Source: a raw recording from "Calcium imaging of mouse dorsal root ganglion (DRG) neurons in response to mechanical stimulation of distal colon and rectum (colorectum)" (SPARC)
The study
The authors remove the mouse colorectum with its spinal nerves and DRGs still attached, keep it in warm Krebs solution, stimulate the colorectum mechanically and then chemically, and image whole ganglia from T12 to S1 to find which neurons respond and where they lie.

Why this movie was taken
It is one of many recordings made to survey responses across ganglia and stimuli. It shows the L1 DRG of mouse 20200930 (saline group); the file name indicates graded distension, in steps from 15 to 60 mmHg. VGLUT2 sensory neurons express the calcium sensor GCaMP6f (brighter when calcium rises); widefield. Only a small share of the neurons serve the colon. Left: fluorescence as deposited, reduced in size. Right: the same field aligned, showing each spot's rise over baseline relative to its surroundings (black none, white 6%), lightly smoothed in space and time. It hides field-wide changes; movement, focus shifts or debris can also light it up, and dust can give rings or crescents. One frame in 7 of 1225 was kept (175 frames), so brief events may be missed. Frame times, stimulus onsets and scale are not recorded. The recording was not selected for its content and may be uneventful.

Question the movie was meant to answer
Do any neurons in this ganglion change their calcium signal during colorectal distension, and if so which, where and when?

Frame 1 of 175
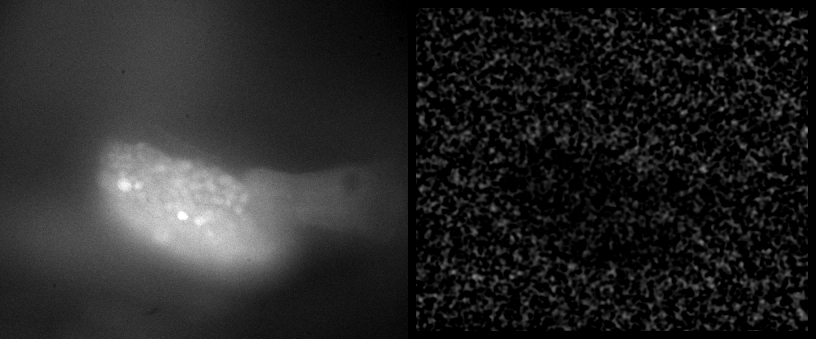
This L1 dorsal root ganglion holds the cell bodies of pseudounipolar sensory neurons, each with one axon that splits into a peripheral branch, which for a few cells runs to the colorectum, and a central branch toward the spinal cord. From other work, stretch of the gut wall opens mechanosensitive channels in colorectal endings. The resulting spikes travel past the ganglion and can invade the soma, where voltage-gated calcium channels open and GCaMP6f brightens. Graded distension should therefore recruit low-threshold afferents first and then high-threshold, probably nociceptive, ones, which in this kind of preparation are those that need more than about 20 mmHg (PMC6513768). Most L1 neurons serve other targets such as skin and muscle, so any response should be sparse.

The ganglion now shows no detectable calcium rise. Rounded somata pack one margin, the opposite side is hazier because widefield light mixes cells at different depths, and a nerve or root leaves one end. A few somata, near the end opposite the nerve and mid-ganglion, are much brighter than their neighbours. They may express more GCaMP, hold high resting calcium or be injured; one frame cannot say, and brightness alone is not activity. The rise map contains only fine noise, weaker over the ganglion, with no soma-sized spot, which gives a quiet starting point.

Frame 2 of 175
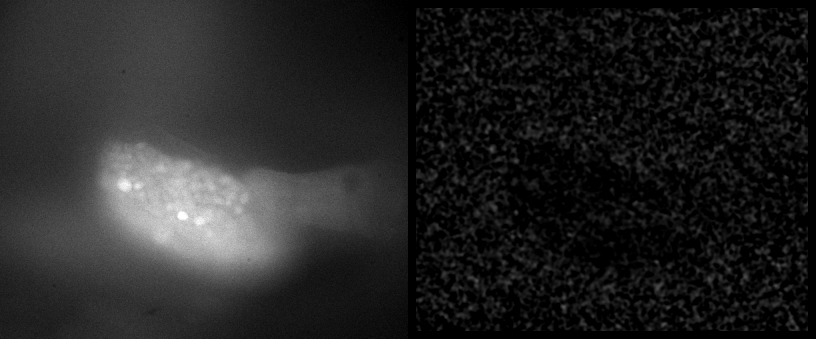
The L1 neurons stay at rest over this interval: no soma raises its calcium measurably above its neighbours. The rise map still holds only fine speckle, with nothing the size of a cell body, and the speckle has dimmed across the whole field, including the bath outside the ganglion, so that drop is noise (temporal smoothing has fewer frames to average at the very start) and not neurons falling quiet.

The few very bright somata keep the same brightness and position. They are not in the middle of a large transient, which fits steady high GCaMP expression or high resting calcium, though two frames cannot separate these. Either distension has not begun, or the pressure so far has not driven enough spikes into any visible soma; the missing stimulus times leave both open. In a closely related preparation a single spike usually lifts somatic GCaMP6f by more than 3% (PMC6513768), so firing in a sharp, superficial soma should probably show. Deep or blurred cells could still fire unseen, so silence here does not prove that no afferent fired.

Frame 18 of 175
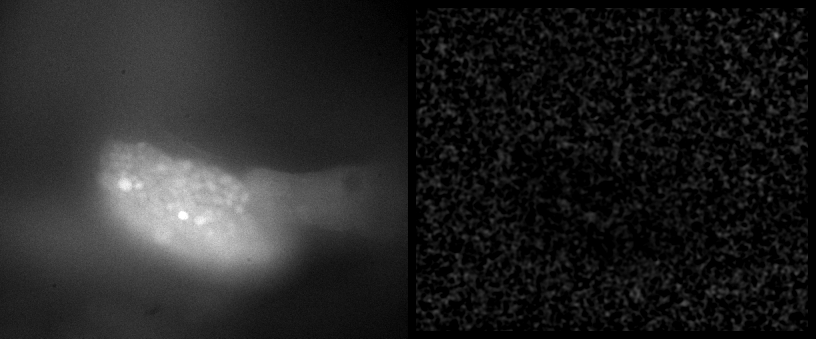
One L1 neuron may already be raising its calcium slightly. The spot lies within the ganglion, between the very bright mid-ganglion soma and the bright pair near the end opposite the nerve. It emerges from the speckle at frames 6 to 9, reaches about 1% by frame 10, and stays in one place at roughly 0.6 to 1% through frame 18, well above the scatter elsewhere in the ganglion when averaged. No sharply outlined soma is visible there, so the cell may lie below focus, which would dilute its fractional change. Low-rate firing with calcium entry slightly ahead of clearance would fit.

The tissue shifts by a fraction of a pixel against fixed dust at about frames 7 to 10, as the spot appears. The shift could be the nerve being tugged as the gut is distended, which would make this a candidate distension response, but it also makes movement a rival explanation. A second, fainter smudge sits at the very bright mid-ganglion soma, where a steep bright edge makes slight movement more likely than spiking.

The bright somata have stayed bright without an obvious decay, which favours high GCaMP expression or steadily raised resting calcium over a single spike-driven transient.

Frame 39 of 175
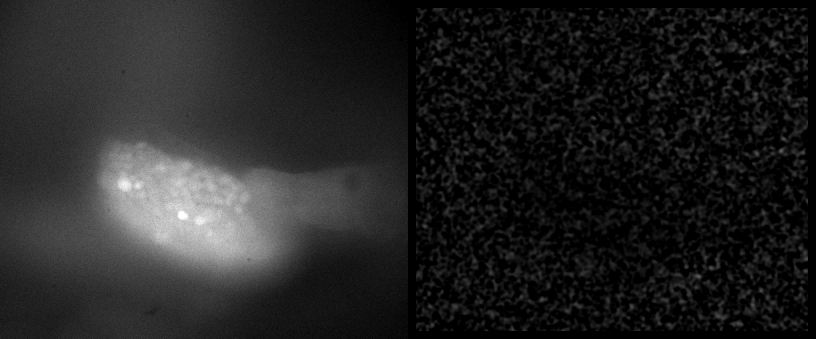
The candidate L1 neuron between the very bright mid-ganglion soma and the bright pair holds its small calcium rise and then loses it abruptly. Its spot stays near 0.6 to 1% through frame 26 and is gone by 28, with no return through 39. The tissue itself moves back only at about frame 32, several frames after the spot has gone, so sideways movement alone explains the loss poorly, although a focus change remains possible. An afferent that fires and then adapts while the stimulus is still held could look like this; in other work, many splanchnic mesenteric afferents adapt rapidly to distension (PMC6288476).

The fainter smudge at the very bright mid-ganglion soma fades into the speckle by frame 39, and no other soma rises. The strongest flicker lies over the nerve and bath, has no cell shape and does not persist, so it is not axonal activity. Noise is lowest over the bright ganglion, so a sustained rise of a few percent in a superficial soma should show. Deeper cells could still be missed, since out-of-focus light from their neighbours dilutes their fractional change. If the shift at frames 8 to 32 was a first distension step, it drove at most one visible cell, and weakly.

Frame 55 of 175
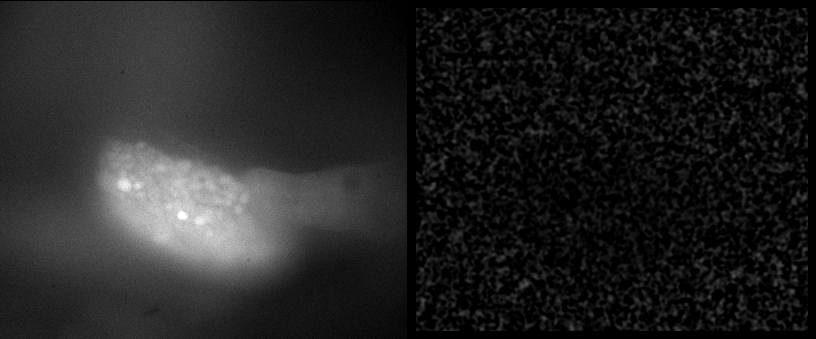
The L1 neurons are quiet: no soma gains calcium measurably over its neighbours, and the rise map shows only speckle that reshuffles from moment to moment, weakest over the ganglion. The first candidate, between the very bright mid-ganglion soma and the bright pair, stays at baseline. The bright somata hold their brightness, as steady expression or raised resting calcium would predict.

The tissue makes a second small sideways shift at about frame 41, in the same direction as at frame 8. Repeated, held tugs fit a gut being distended in steps, so this silence may fall within a second step and not before any stimulus. If so, this step recruits no visible afferent, and the first candidate does not repeat its earlier rise, which weakens the case that it encodes pressure.

The cells also show little sign of strong spontaneous firing, which fits other work in which many colorectal afferents are silent or fire only sparsely until the gut is stretched. L1 is a plausible place for a response, since mouse colorectal tracing labels somata at T13 to L1 as well as L5 to S1 (PMC6513768), but they are a minority.

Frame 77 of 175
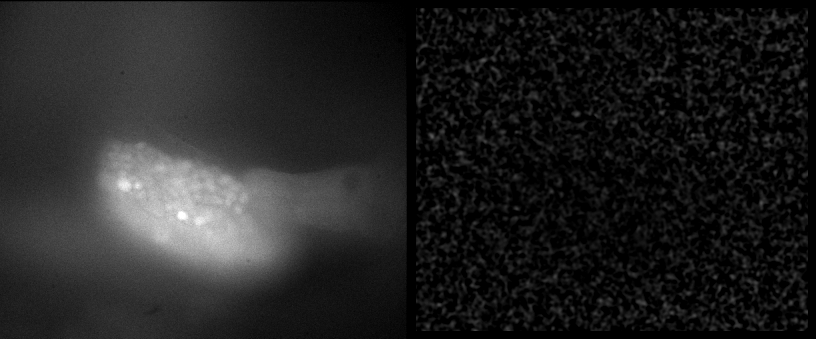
The L1 neurons still show no calcium response: none of the visible somata rises clearly above its neighbours, and the speckle over the ganglion keeps reshuffling without settling on a cell. The very bright somata hold steady too, so nothing here suggests that they are firing more.

The tissue moves back at about frame 65 and shifts again, further, at about 74, a third held tug that fits stepped distension better than random drift. Frames 55 to 64 would then be the end of a second step, 65 to 73 a rest, and 74 to 77 the start of a stronger third step. The kind of afferent matters for reading this silence. L1 colorectal afferents travel in the splanchnic pathway, where low-threshold muscular afferents are rare and adapt faster than pelvic ones, and where the common mesenteric afferents often adapt rapidly and need noxious pressures (PMC6288476). Little sustained calcium at mild pressure is therefore what L1 would be expected to show. The frames argue against strong, sustained recruitment of superficial cells so far, but not against brief or deep activity.

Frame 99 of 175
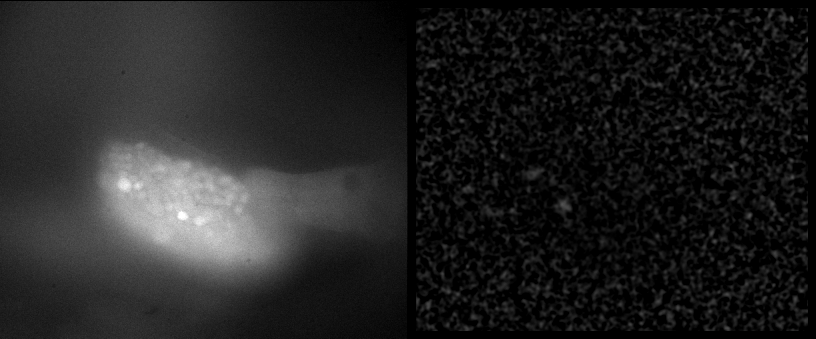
One L1 neuron is probably raising its calcium again, now more strongly. The spot lies between the very bright mid-ganglion soma and the bright pair, the same place that showed a weaker rise at frames 8 to 26. It leaves baseline at about frame 79, reaches 1% by 82 and 1.3 to 1.5% by 88, and is still at about that level at 99. The tissue shifted at about frame 74, so the rise starts after that tug and climbs over several frames, as repetitive firing would produce when calcium entry outpaces extrusion. When the tissue returns toward rest at about frame 98, the spot does not fall with it, so sideways movement alone explains it poorly; a slow focus change is harder to exclude. If the tug marks a distension step, a stretch-sensitive afferent is possible.

A second, elongated patch appears beside the bright pair, first at about frame 91 and near 1% by 98. It sits at a steep bright edge, so slight movement or refocusing is at least as likely as recruitment of another cell. Most somata remain quiet.

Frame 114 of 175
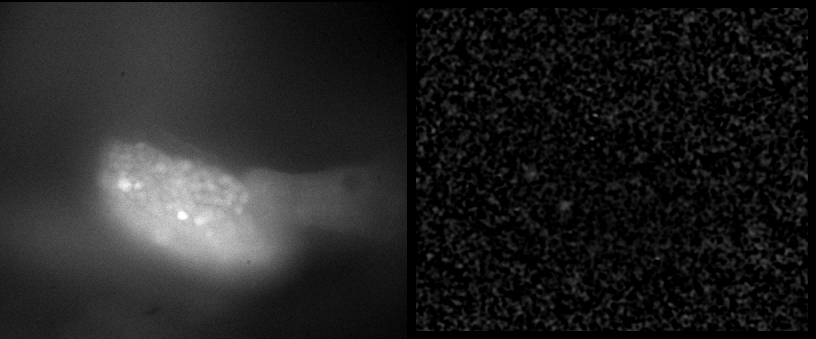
The candidate L1 neuron keeps its small calcium rise through this interval, with one partial dip, and no clear new cell joins in. Between the very bright mid-ganglion soma and the bright pair, its spot holds at about 1.6% and roughly soma size at frames 104 to 107, falls to about 1% at 110 and 111, is back near 1.6% at 112 and 113, and is lower again at 114. It never reaches baseline, so one short dip is too close to noise to call adaptation or bursting.

The tissue is back near rest from frame 98 to 105 while the spot stays high, then makes its largest shift yet at about 106, when fixed dust specks begin to glint. Sideways movement therefore does not explain the rise itself, though it may blur or dim the spot around the dip. If the shift is a fourth and strongest distension step, this cell does not visibly step up with it.

The patch beside the bright pair holds at about 1 to 1.4% across the same frames and does not share the dip clearly. It remains a weak second candidate because it lies on a bright edge. Most other somata stay quiet.

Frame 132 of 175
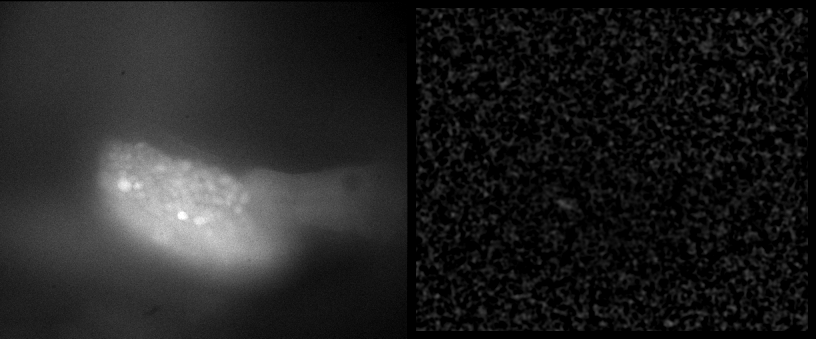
The candidate L1 neuron, between the very bright mid-ganglion soma and the bright pair, sustains its small calcium rise through this interval. Its spot is clearest at frames 117 to 120, at about 1.6 to 1.9%, and then eases slowly to 1.1 to 1.5% from 121 to 132 without returning to baseline. At 132 it looks like an oblique streak, but its strength is unchanged, so the shape is probably noise on a weak, blurred cell. Steady low-rate firing with summed calcium could hold this level; the frames give no support for separate bouts.

The tissue stays displaced until about frame 130, then moves back, and the dust glints vanish. The candidate does not fall with that return, so it follows neither the start nor the end of the shift. Sideways movement therefore explains it poorly, and a direct, graded pressure code looks unlikely too.

The patch beside the bright pair holds to about 118 and then fades to the speckle by 129, still during the shift. Its different time course weakens the idea of shared drive. The other somata show no clear step, so no broad recruitment of afferents is visible.

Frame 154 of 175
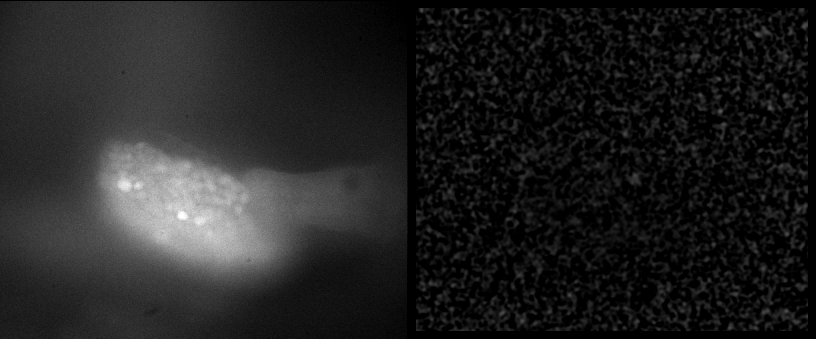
The candidate L1 neuron between the very bright mid-ganglion soma and the bright pair loses its calcium rise gradually. Its spot holds near 1.3% to frame 134, is about 0.9% from 136 to 142, near 0.5% at 150 and about 0.3% at 154. With recordings in this series lasting 30 to 35 s, this decline takes several seconds. Somatic GCaMP6f usually recovers within 1 to 2 s after spikes (PMC6513768), so tapering firing or slow calcium clearance would be needed, and slow refocusing would look the same. The fall starts after the tissue moved back at about frame 131, which allows firing that outlasts a stimulus but does not prove it.

A small rise is also developing at a soma among the rounded cells nearest the nerve. Its spot was already creeping up before this interval, reaches about 1.2% at 144 and 145, and is about 1% at 154. It does not step with any tissue shift, and a few other somata near the ganglion's margin creep up in the same slow way, so gradual refocusing or uneven bleaching is at least as likely as calcium entry. The very bright somata show no rise, so broad afferent recruitment is still absent.

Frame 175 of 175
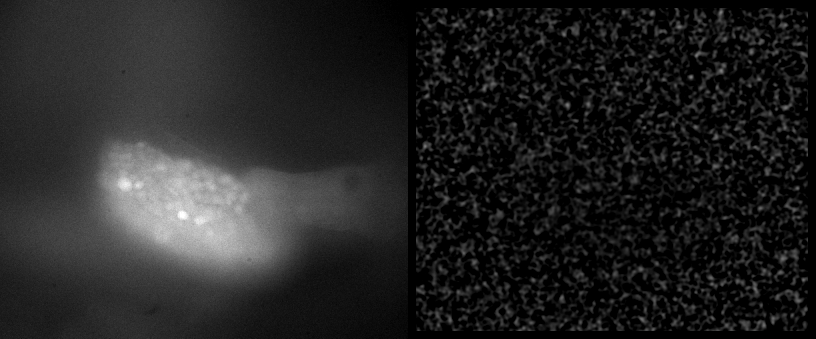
A soma among the rounded cells nearest the nerve is slightly brighter than its surroundings, but this is weak evidence of a calcium response. Its spot stays in the same place at about 1% from frame 155 to 170 and reaches about 1.5% near 172, continuing a slow, almost straight climb that began many frames ago. Firing tied to a stimulus would be expected to start and stop, whereas this climb has no onset and the tissue is nearly still. A few other somata near the margin creep up too, so slow refocusing or uneven bleaching is at least as likely as low-rate firing. At 175 it is only faintly distinguishable because noise grows everywhere, bath included, as smoothing runs out of frames.

The earlier candidate, between the very bright mid-ganglion soma and the bright pair, reaches baseline by about frame 159 and does not return. The very bright somata show no rise over their neighbours, as high expression or raised resting calcium would predict. This ganglion therefore shows one modest candidate, which may be stimulus-related, and weaker, slower changes that probably are not, with no broad recruitment. Brief or deep responses may have been missed.

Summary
The L1 DRG houses sensory somata, a few of which probably serve the colorectum. From other work, gut stretch opens mechanosensitive channels in their endings. Spikes that invade the soma open voltage-gated calcium channels, and GCaMP6f brightens. Stronger distension should recruit higher-threshold cells.

Here the ganglion stayed almost silent. One candidate, between the very bright mid-ganglion soma and the bright pair, rose twice in the same place: by about 1% at frames 8 to 26, ending abruptly, and by 1 to 2% from about frame 79. The second rise held through 134 with only a brief partial dip, then declined slowly to baseline by about 159. A patch on a bright edge beside the pair (91 to 128) was less convincing. A soma near the nerve crept up by a percent or so late in the movie, without an onset. The brightest somata only dimmed slowly with the rest of the tissue, as bleaching would produce; the core of the mid-ganglion one is clipped on the display.

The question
The movie answers this only partly. No neuron shows a large, unmistakable transient, and no broad recruitment occurs. Timing can be inferred: against fixed dust the tissue shifts and holds at about frames 8 to 31, 41 to 64, 74 to 97 and 106 to 130, mostly by larger amounts in the later episodes, and a second recording of this ganglion shifts at nearly the same frames. Four equal holds fit the published protocol of 15, 30, 45 and 60 mmHg for 5 s each (PMC6513768), so these are probably the pressure steps, though no pressure is recorded.

On that reading the candidate rises after the first and third steps, not the second, stays up between the third and fourth, and gains nothing at the fourth. It may be a distension-sensitive afferent, but it does not follow pressure, and slow focus change remains possible. An L6 ganglion from an inflamed (zymosan) mouse in the same dataset shows a soma rising by about 3 to 6% in four separate episodes, so this kind of recording can reveal step-locked responses. None as clear appears here. Brief, deep or field-wide signals may be missed, so near-silence does not show that L1 lacks colorectal afferents.

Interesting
1. A few somata are much brighter than their neighbours yet show no transient. They could express more GCaMP, hold raised resting calcium or be injured. The lack of transients is clear; the cause is not. A calcium-independent co-expressed reference or ratiometric dye, a viability stain and a closing high-potassium challenge would help separate these.

2. The candidate's second rise spans about 80 kept frames and falls over several seconds, while somatic GCaMP6f usually recovers within 1 to 2 s (PMC6513768). If real, this suggests continued low-rate firing or slow calcium handling more than one spike burst. Confidence is low to moderate that it is a cell, and low that it is distension-driven. Its rise survives the tissue's return between the last two shifts, which argues against sideways movement, but a second recording of this ganglion, labelled as another layer, shows no rise at the matching place. Tracing that soma at full rate with focus tracking, repeating distension with logged pressure, and blocking spikes with lidocaine would test it.

3. The apparent steps recruit few or no L1 cells. Splanchnic colorectal afferents are often high-threshold and rapidly adapting, and low-threshold muscular ones are rare (PMC6288476), which could make L1 quieter than sacral ganglia; few colonic cells in focus would look the same. Confidence is low. Randomised pressure steps with undistended controls, plus retrograde tracing from the colorectum, would show whether the visible cells are colonic afferents and what their thresholds are.

